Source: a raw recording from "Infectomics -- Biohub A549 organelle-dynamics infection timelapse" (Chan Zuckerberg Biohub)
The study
The archive collects 3D light-sheet and label-free timelapses of live A549 human lung adenocarcinoma cells carrying fluorescent organelle reporters, with or without virus. With this marker, six fields of Zika virus infection (MOI 5, well C2) and six uninfected fields (well C1) were filmed.

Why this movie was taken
It is one Zika field of that collection, not chosen for what it shows. Top panel: fluorescence, green = G3BP1 (cytosolic; gathers in stress granules), magenta = mCherry viral infection sensor. From general knowledge, not the record, such sensors are anchored in the endoplasmic reticulum and move into the nucleus once cut by the viral protease. Bottom panel: label-free phase of the same field, one plane. 0.186 µm per pixel; 66 frames, 30 min apart, from 3.5 to 36 h after infection (taking the archive's 'hours post perturbation' as the first frame). Frames 44-45 are empty in the archive and shown black. Fluorescence is a projection that may not span the cells' whole depth, shown with gamma 0.7 and fixed contrast; the brightest parts can saturate. Bleaching, drift and focus are uncorrected. Fields of one well can overlap.

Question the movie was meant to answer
Do the distributions of G3BP1 and the sensor, and the cells' appearance in phase, change over time after Zika virus is added, and if so when and in which cells?

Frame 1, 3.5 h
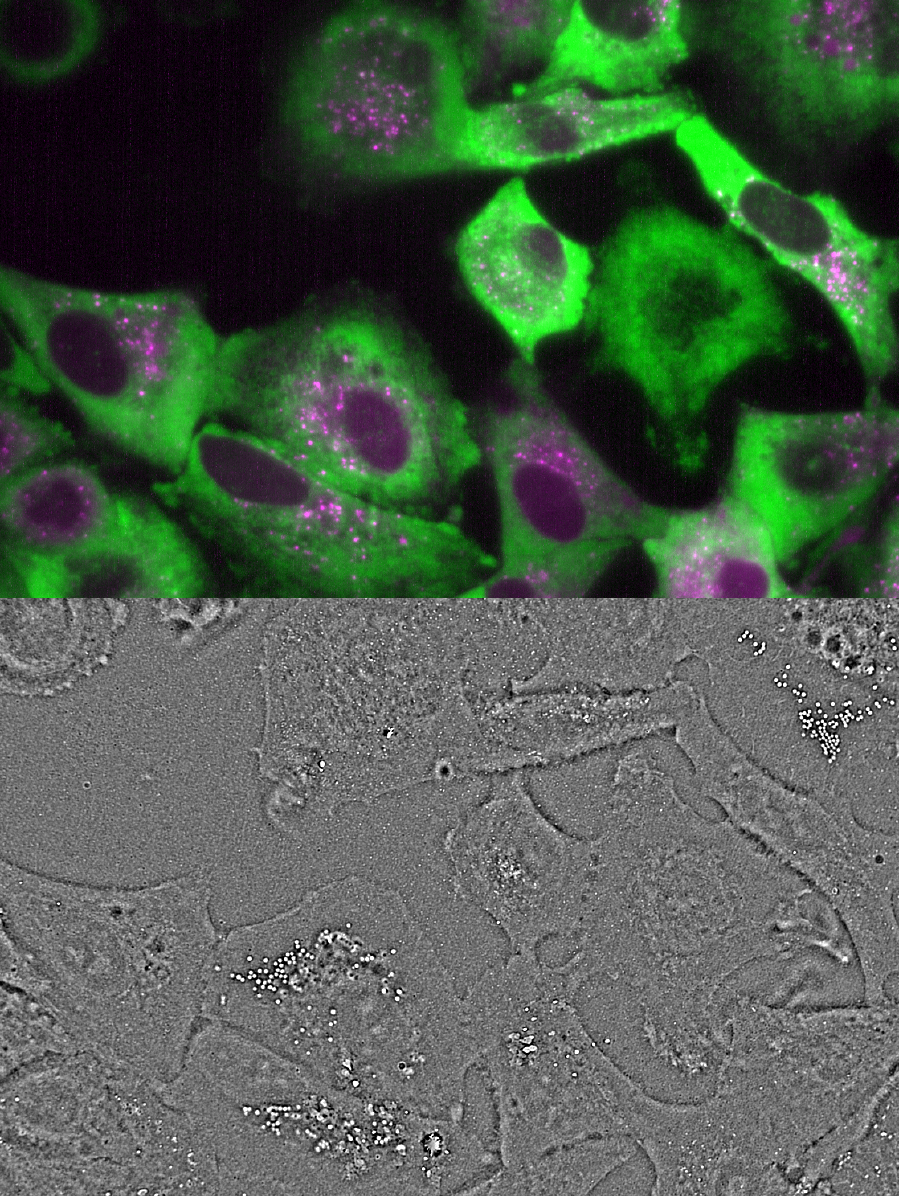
These are A549 lung carcinoma cells a few hours into Zika infection, and their cytoplasm still looks unstressed. G3BP1 is an RNA-binding protein that normally stays dispersed in the cytosol. When translation initiation stalls, for instance after PKR senses double-stranded RNA, it condenses with untranslated mRNA into stress granules. Zika's RNA is translated at the ER into a polyprotein that the viral NS2B-NS3 protease helps to cut. That activity should free the sensor to enter nuclei, so the movie can ask which cells build up protease and whether they form granules; in other work, Zika often suppresses them.

Here G3BP1 fills the cytoplasm smoothly and is largely excluded from nuclei, with no clear granules; its level varies widely between cells, probably through uneven reporter expression. The sensor sits mainly in perinuclear puncta rather than an ER-like network, perhaps because mCherry accumulates in lysosomes. Several nuclei already hold faint sensor signal, most likely a baseline at this early hour, so only a later rise would indicate infection. One spread cell shows almost no sensor and may be unable to report.

In phase, the cells are mostly flat and attached, and some hold clusters of refractile granules, possibly lipid droplets or lamellar bodies.

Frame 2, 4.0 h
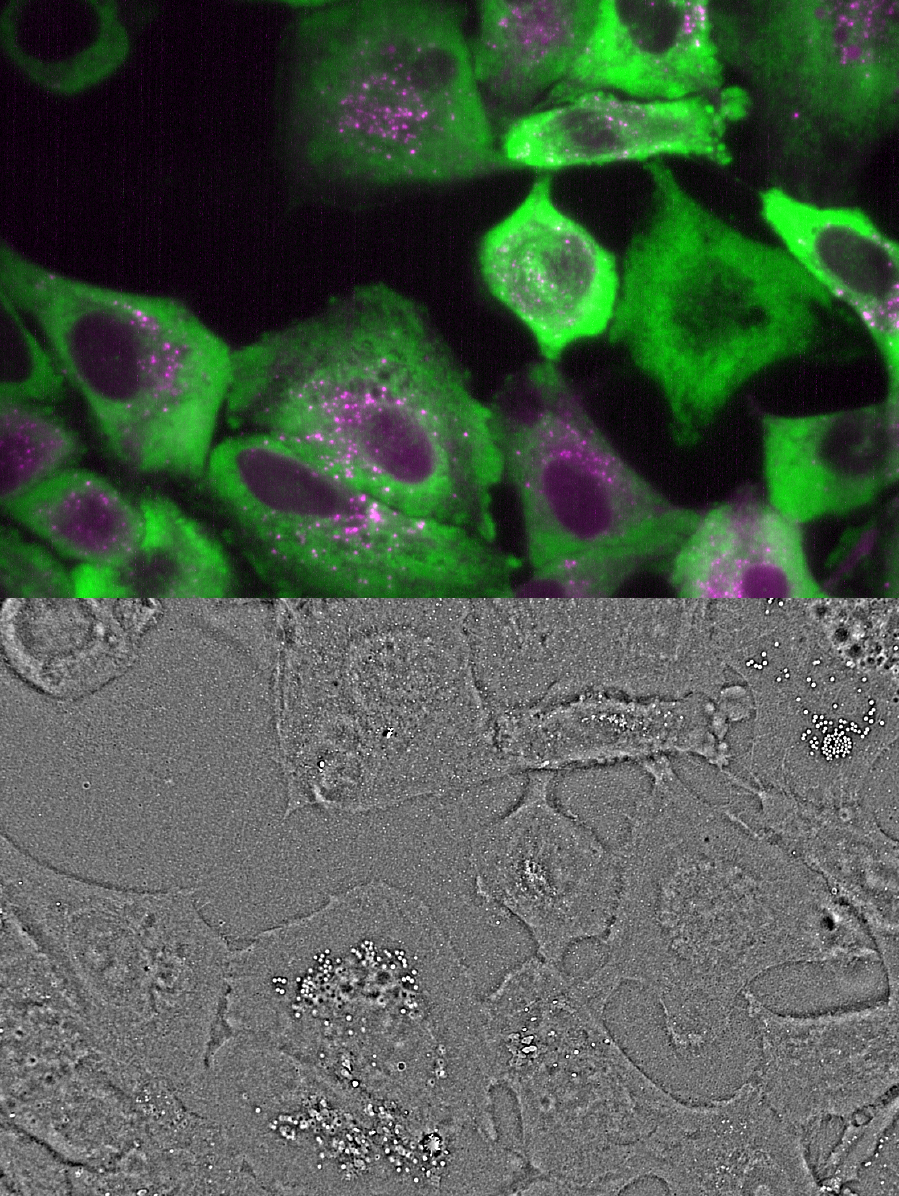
The cells are remodelling their adhesions and shape, with no visible stress response or infection signal yet. Allowing for the field's shared shift, two elongated neighbours have lost their end-to-end contact. One has pulled its tip back by roughly 16 µm, leaving a thin strand that is probably a retraction fibre, while the other has become blunt, with small blebs at its freed end. Actomyosin contraction after adhesion release would explain both.

The sensor-poor cell has extended a pointed protrusion into the space beside them. The compact cell next to it has drawn in its sides but stays attached by narrow processes. Its stronger G3BP1 signal, which now partly overlies the nucleus, probably reflects a thicker cell rather than more protein.

G3BP1 remains dispersed without clear granules, and nuclear sensor shows no convincing rise, so this motility is most simply ordinary A549 behaviour, although infection cannot be excluded. In one cell, refractile granules have gathered into a tight rosette, suggesting active intracellular transport.

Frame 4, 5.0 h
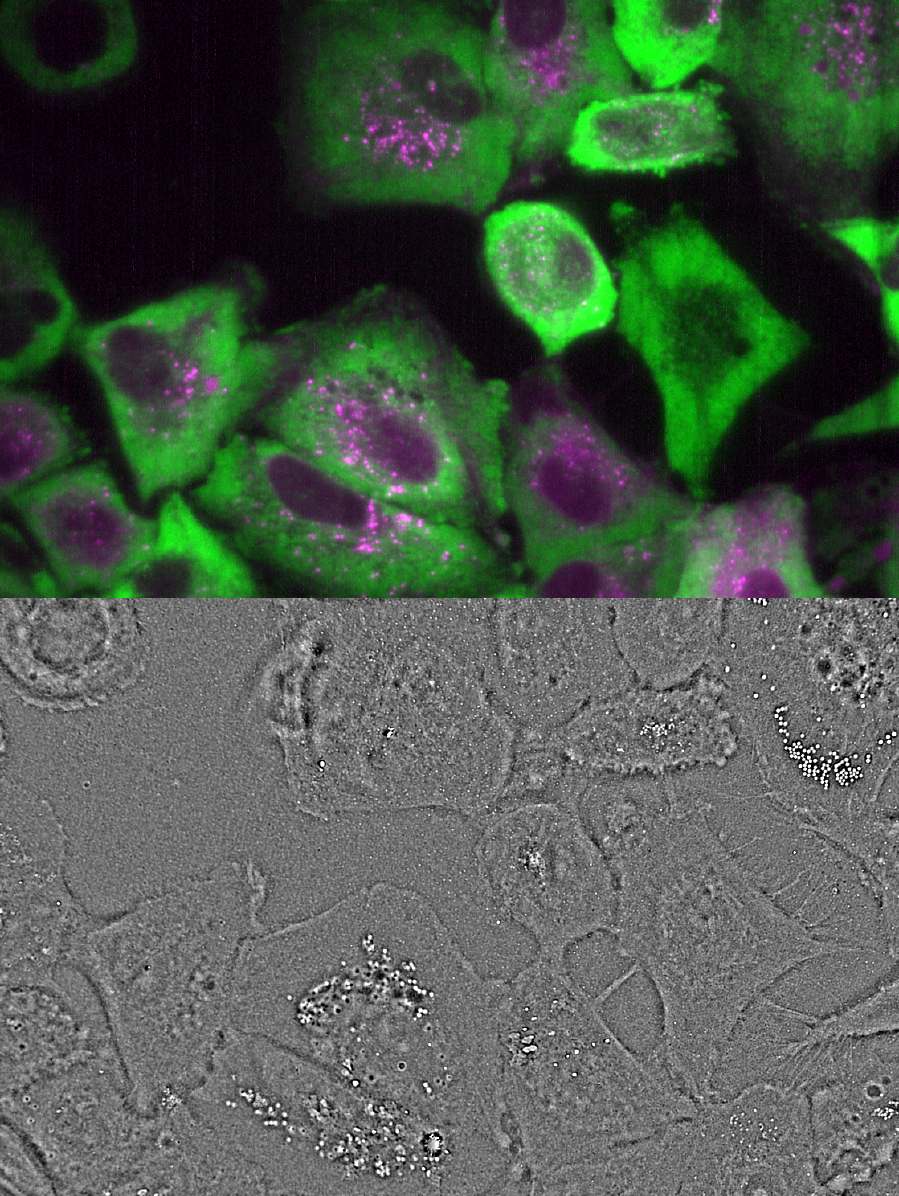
The cells keep trading old attachments for new ones, still without a visible stress or infection response. The sensor-poor cell first pushes a ruffled tip toward the cells below, then draws out into a tapered arm that reaches them as its sides narrow. Its neighbour withdraws on the other side, and fine strands now span the widening gap, probably retraction fibres still anchored to the substrate. The compact cell has lost its upper process and rounded further, while the elongated cell above has released its other end from the large spread cell and shortened by roughly a third. That spread cell has raised thick folds along its free edge, probably actin-driven ruffles.

The granule rosette has opened into a crescent, so it was a passing arrangement, consistent with active transport.

G3BP1 remains diffuse and nuclear sensor shows no convincing rise. Brighter G3BP1 in the narrowing sensor-poor cell probably reflects greater thickness. Ordinary motility still explains these changes.

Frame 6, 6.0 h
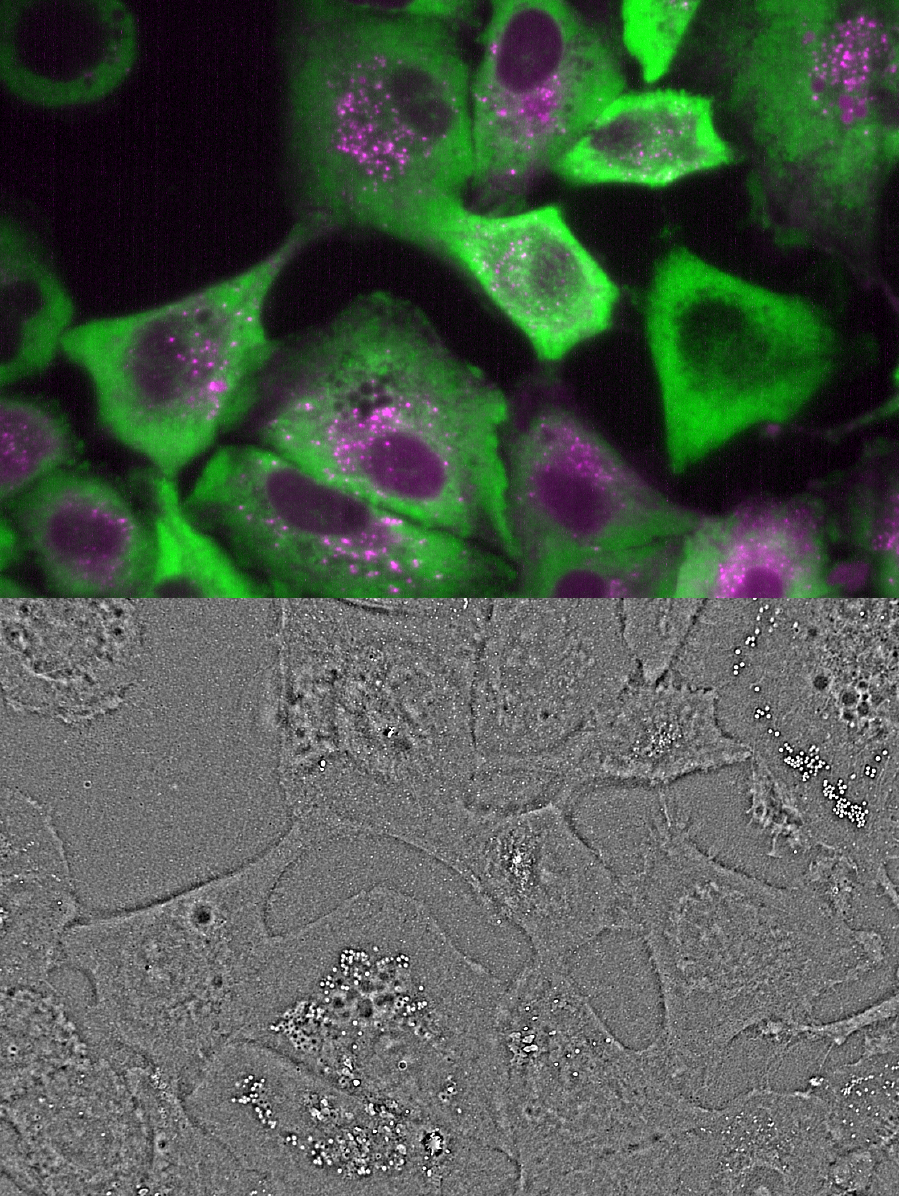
The cells are now rebuilding contacts, showing that the earlier rounding was reversible. The compact cell has sent a process to the large spread cell above it, first as a narrow bridge, then as a broad junction. As it flattens, its nucleus again stands out dark against G3BP1, which supports the view that thickness caused the earlier overlap. A cell across the gap has extended a long, tapered arm to the same spread cell, probably by actin-driven protrusion. The sensor-poor cell instead shortens its lower arm and broadens on its opposite side, becoming triangular.

In one lower cell, the granule crescent has regrouped into a cluster beside the nucleus. Round G3BP1-free voids have become clear there, matching vesicles among the granules in phase. These are probably vacuoles or lipid droplets excluding cytosol; Zika can cause vacuolation in other work, but one cell this early does not establish it.

No clear stress granules have formed, and nuclear sensor still shows no convincing rise.

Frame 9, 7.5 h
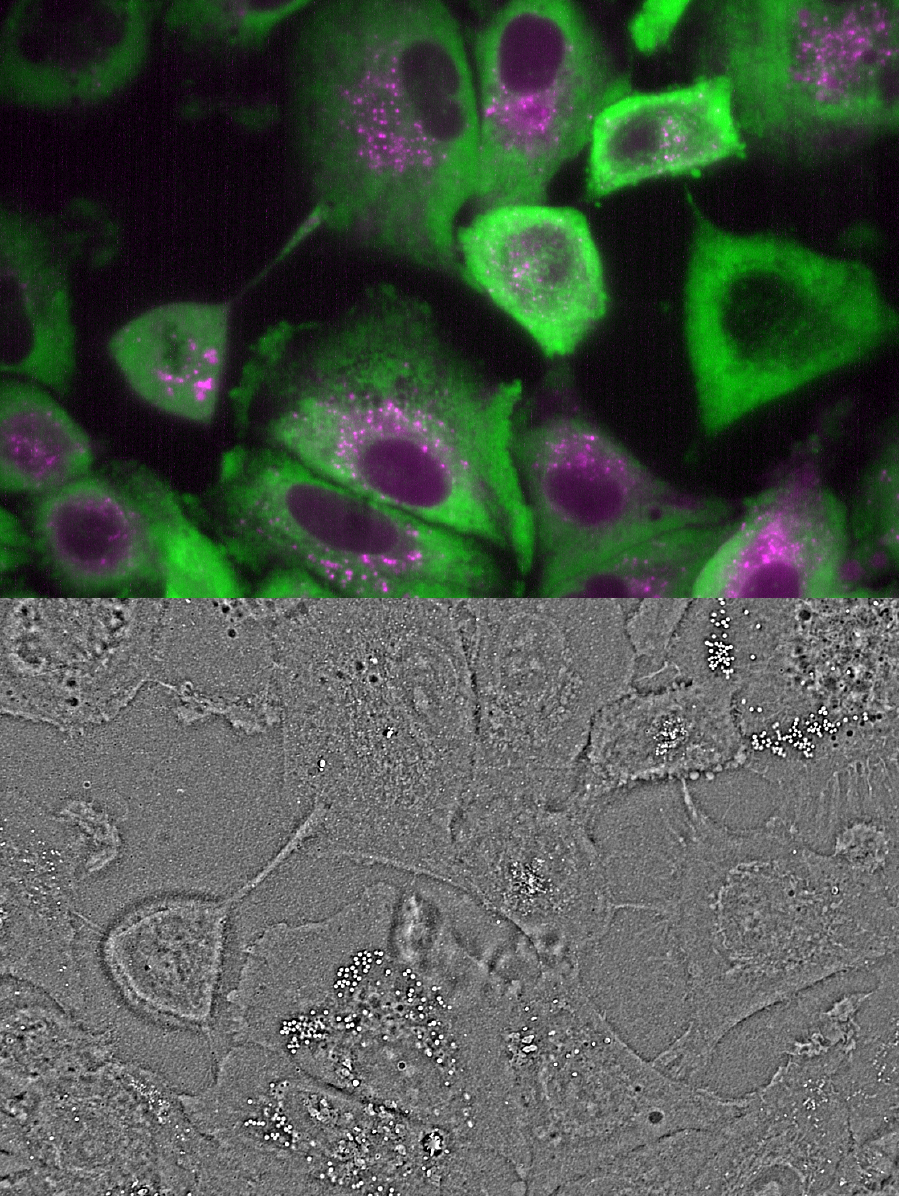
One cell has abruptly rounded, most likely to enter mitosis. The cell that had stretched an arm to the large spread cell thickens that arm at 6.5 h and still shows a clear G3BP1-free nucleus at 7.0 h. By 7.5 h it is a compact body about 22–24 µm across, joined to the spread cell only by a strand of roughly 24 µm. G3BP1 now fills the former nuclear region except for a faint central band, as expected if the nuclear envelope has broken down and the chromosomes have gathered there. Its strong phase rim suggests it is thick, and its sensor puncta are crowded to one side. Adhesion loss and actomyosin contraction are part of normal mitotic rounding; injury is less likely, though chromatin is unlabelled. Its G3BP1 remains diffuse, so stress granules do not accompany the rounding.

The granule-rich cell below pushes a ruffled lamella into the vacated space. Its large G3BP1-free voids shrink or disperse, making progressive vacuolation unlikely here. The compact cell's broad junction has also narrowed as it rounds again, so that contact was short-lived.

Nuclear sensor still shows no convincing rise in any cell.

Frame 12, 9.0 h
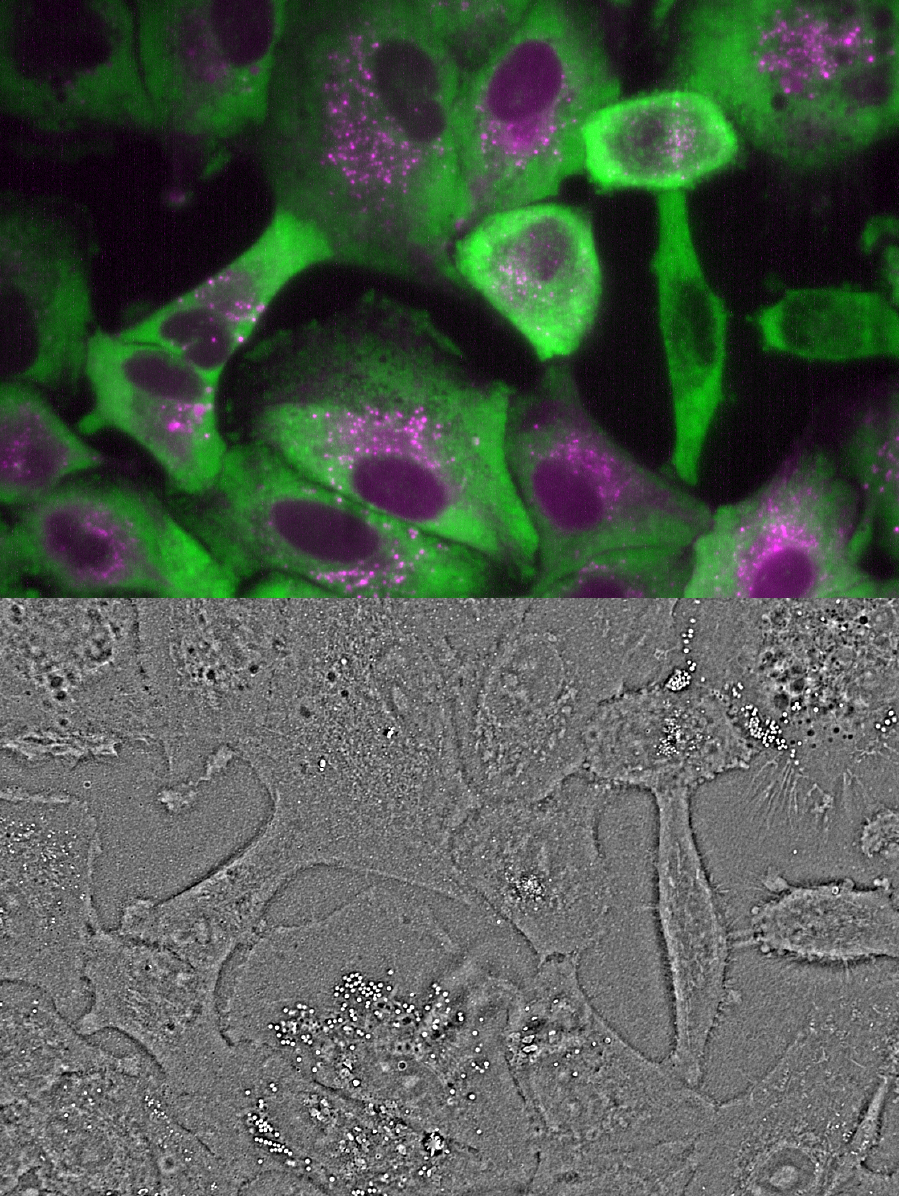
Two cells have divided, so at this stage the culture is still proliferating. The cell that rounded at 7.5 h appears as two bodies joined at a narrow neck by 8.0 h, and by 9.0 h it is a pair of spreading daughters, each with its own nucleus. One daughter spreads along the line of the old strand to the large spread cell, consistent with retraction fibres guiding re-adhesion.

The sensor-poor cell is still flat at 8.0 h, rounds and splits by 8.5 h into two spheres fringed with fibres, and by 9.0 h its daughters have elongated. Both remain sensor-poor, as expected if they inherited little reporter, so neither may be able to report infection. Their dim G3BP1 at 8.5 h may reflect height outside the projection.

G3BP1 stays diffuse through both divisions, and nuclear sensor shows no convincing rise. Dividing cells could still be infected.

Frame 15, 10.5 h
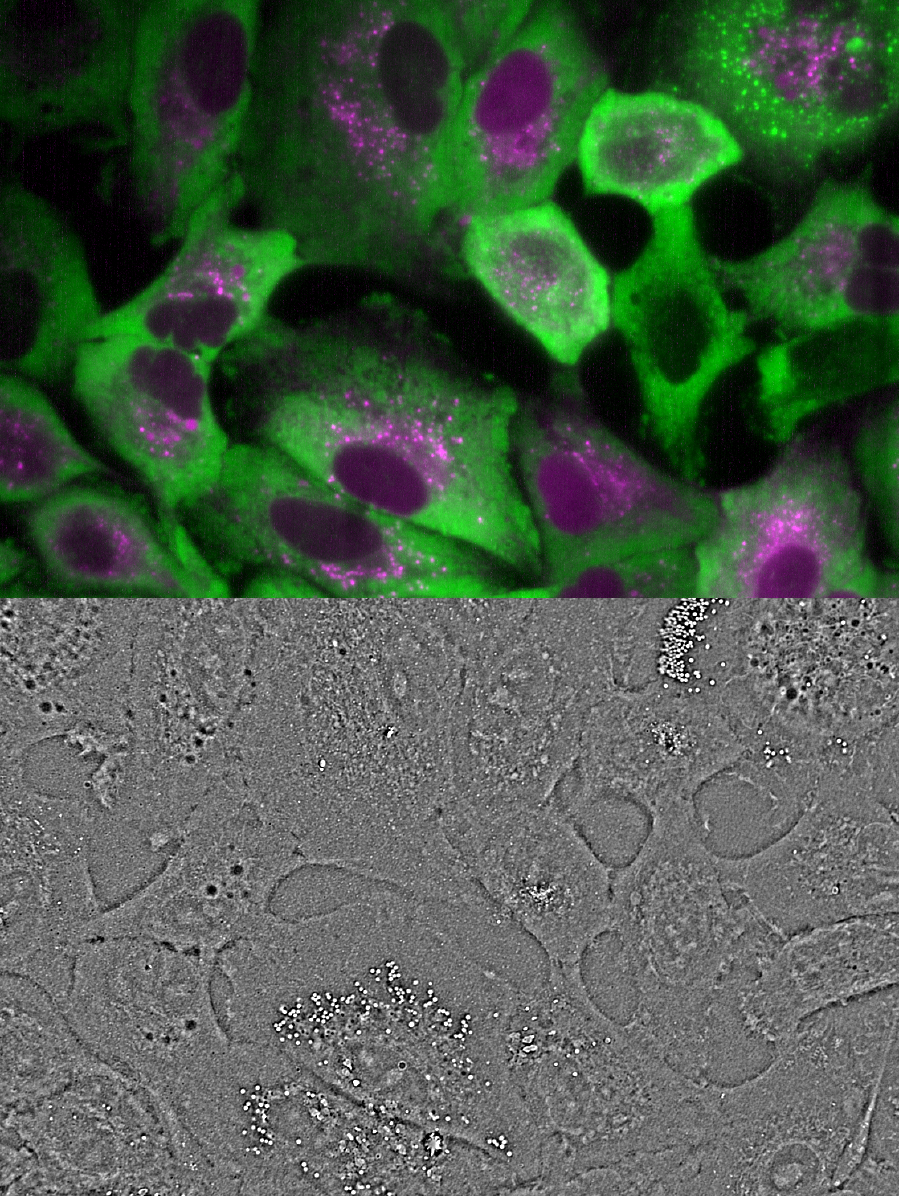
One large cell next to the upper compact cell has mounted the first clear stress-granule response. Its G3BP1 is still diffuse at 10.0 h, but by 10.5 h it has condensed into many small bright foci across the cytoplasm, so assembly took at most about 30 minutes. This speed fits condensation of existing G3BP1 with mRNA released from stalled translation. PKR sensing viral RNA and phosphorylating eIF2α is a plausible trigger, but its nuclear region, which already seems to hold several small rounded sensor-filled bodies, shows no clear sensor rise, so infection is unproven. Neighbours in the same medium keep diffuse G3BP1, which argues for a cell-specific trigger. This cell was already rich in vesicles in phase, so other intrinsic stress is possible.

Elsewhere, two nuclei, one between the spread and upper compact cells and one below the sensor-poor daughters, begin to hold more sensor, by about a quarter since 9.0 h. The change is small, but early protease activity is possible.

The sensor-poor daughters flatten and send out processes; one now bridges the compact cells and a cell advancing from the side. The other pair's daughters have spread too, with lobed nuclei, perhaps from uneven nuclear reassembly after mitosis.

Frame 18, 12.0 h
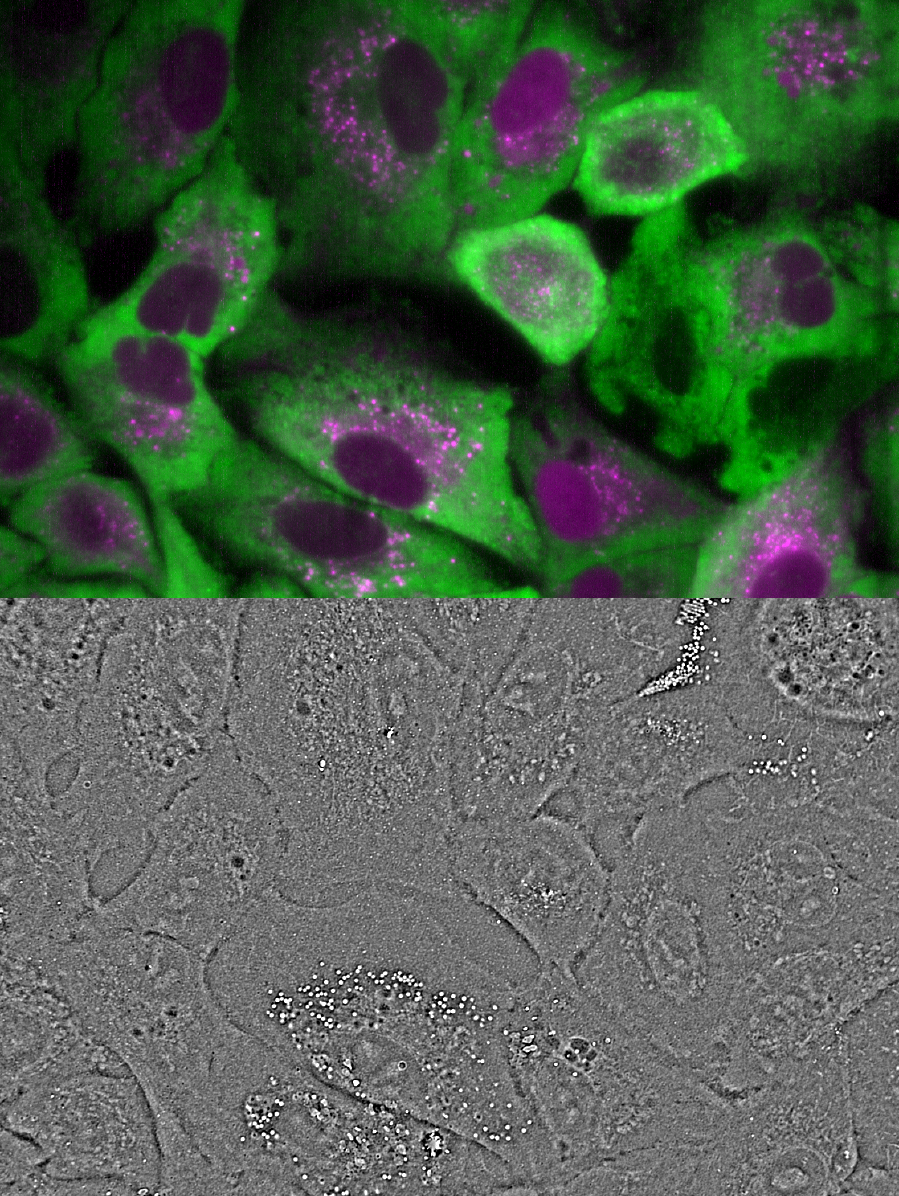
The stress-granule response in the large cell has reversed, so its translation block was probably temporary. Its many small G3BP1 foci become fewer and coarser by 11.0 h, thin out at 11.5 h, and give way to diffuse G3BP1 by 12.0 h. Fusion of liquid-like granules would explain the coarsening, and restored translation would release mRNA and dissolve them. If eIF2α phosphorylation was the trigger, GADD34–PP1 could have removed it; in hepatitis C infection, this feedback makes granules come and go. The cell remains vesicle-rich without a clear nuclear sensor rise, so infection is still unproven.

The sensor-poor daughters spread broad lamellae, meeting each other and a neighbour with two apposed nuclei or nuclear lobes, and closing much of the gap. The lower compact cell contracts with small surface blebs at 11.5 h but smooths by 12.0 h, suggesting a brief cortical contraction rather than death.

The cell below, with a few vacuole-like G3BP1-free voids, now shows a real nuclear sensor gain: about 30% since 10.5 h and nearly twice its level at 7.5 h. The nucleus between the spread and upper compact cells gains similarly, while the granule-rich and upper compact cells stay flat. A cell-specific rise fits sensor cutting by viral protease; in A549 cells with a similar reporter, single nuclei turned positive from about 9.5 h (PMC5850402).

